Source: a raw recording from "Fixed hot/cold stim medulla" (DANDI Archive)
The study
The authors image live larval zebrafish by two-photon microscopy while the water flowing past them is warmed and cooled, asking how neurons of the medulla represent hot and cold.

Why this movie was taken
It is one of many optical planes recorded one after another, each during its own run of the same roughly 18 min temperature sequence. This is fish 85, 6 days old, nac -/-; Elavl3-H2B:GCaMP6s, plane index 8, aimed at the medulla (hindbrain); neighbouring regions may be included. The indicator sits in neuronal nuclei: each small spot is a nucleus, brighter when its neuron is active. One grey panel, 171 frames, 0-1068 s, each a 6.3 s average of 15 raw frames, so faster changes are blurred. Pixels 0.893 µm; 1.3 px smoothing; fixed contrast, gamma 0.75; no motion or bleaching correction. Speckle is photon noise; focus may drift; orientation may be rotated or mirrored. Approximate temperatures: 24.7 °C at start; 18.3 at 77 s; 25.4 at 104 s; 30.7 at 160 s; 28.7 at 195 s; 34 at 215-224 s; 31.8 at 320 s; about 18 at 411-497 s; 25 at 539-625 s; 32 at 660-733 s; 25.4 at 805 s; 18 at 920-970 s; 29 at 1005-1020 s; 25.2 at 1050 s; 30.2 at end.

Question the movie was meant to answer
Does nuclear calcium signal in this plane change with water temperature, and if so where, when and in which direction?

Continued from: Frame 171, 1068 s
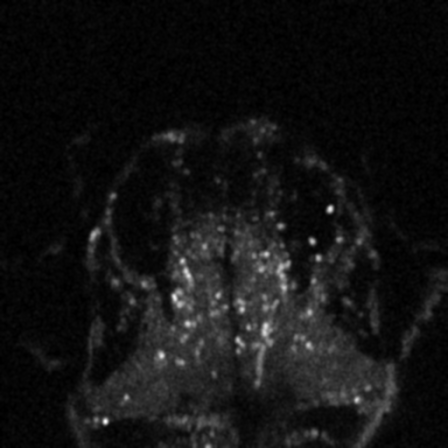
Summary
Hindbrain neurons in this larva respond mainly when water temperature changes, and much less to the temperature held. In other work, trigeminal neurons respond to heat [PMC12633415] and brainstem circuits help control thermal navigation [PMC12151342]; here, nuclear GCaMP6s reports calcium after firing, smoothed over seconds. From a quiet baseline at 24.7 °C, cooling recruited neurons in the outer wings and lateral pockets, then both medullary halves (38-75 s). Rewarming silenced most of them by 107 s. Cooling repeated this sequence at 352-408 s and 867-924 s. Many cells faded during the 18 °C holds, probably through adaptation or because they follow falling temperature, while a minority stayed active (446 s).

Heating past about 29-32 °C recruited a sparser population in the central medulla and wing bases five times (157, 207, 647, 1005 and 1068 s); the first four responses faded within about 30 s even when the water stayed warm, and the last ends with the recording. A few midline nuclei stayed visible through much of two warm periods. Widespread activity at 591 s came at a steady 25 °C, so arousal or movement probably also drives this tissue. The focal plane shifts repeatedly and partly in step with temperature, which leaves the fate of single cells uncertain.

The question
The movie answers it partly. At population level, nuclear calcium clearly rises with temperature change. Cooling drives the wings, lateral pockets and medulla (57-75, 371-421, 905-924 s), starting well above 18 °C in the later coolings (352, 748-792 s) and ebbing when cooling slowed at 805 s. Heating drives mainly the medullary halves, midline and wing bases (157-163, 207-226, 647-666, 1005, 1068 s). The 1005-1068 s pulses show the contrast best here: medulla on heating, outer stronger wing on cooling. A shallower-numbered plane of the same fish shows it too, with the wings bright in cold and the central medulla bright at 163 s. Rewarming lowers the signal in cold-recruited cells (107, 547, 993 s), but suppression below baseline isn't established. Sustained level coding, single-cell tuning and independence from swimming remain unresolved because of temperature-linked focal drift, bleaching and the lack of a behavioural record. The lateral-pocket cells could be ganglion or lateral hindbrain neurons.

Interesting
1. In all three major coolings, neurons in the outer wing and lateral pockets reached half their rise about 15-30 s before the central medulla. This could be a relay from sensory to premotor neurons, or two populations with different thresholds. The order is secure; its cause is not. Faster volumetric imaging, varied cooling rates and laser ablation of wing neurons could separate these.

2. Neurons on both sides fired near-synchronously at 591 s without a temperature change, and the signal largely decayed by 603 s, with focal shifts. A deeper plane of the same fish shows a similar one-frame burst at another time, 622 s, also near 25 °C, as expected of spontaneous struggles or arousal bouts. Such bouts might also amplify thermal responses. Real activity is likely, its cause uncertain. Simultaneous tail recording, or fictive swimming in paralysed fish, would test this.

3. The stronger wing's marginal row brightened in several contexts: early rewarming (88 s), heat (245 s), the cold hold (490 s) and cooling from warm (792 s). It could hold mixed cell types or neurons sensitive to temperature reversals. Confidence is low because of drift. Randomised steps with volumetric tracking of each nucleus would distinguish them.

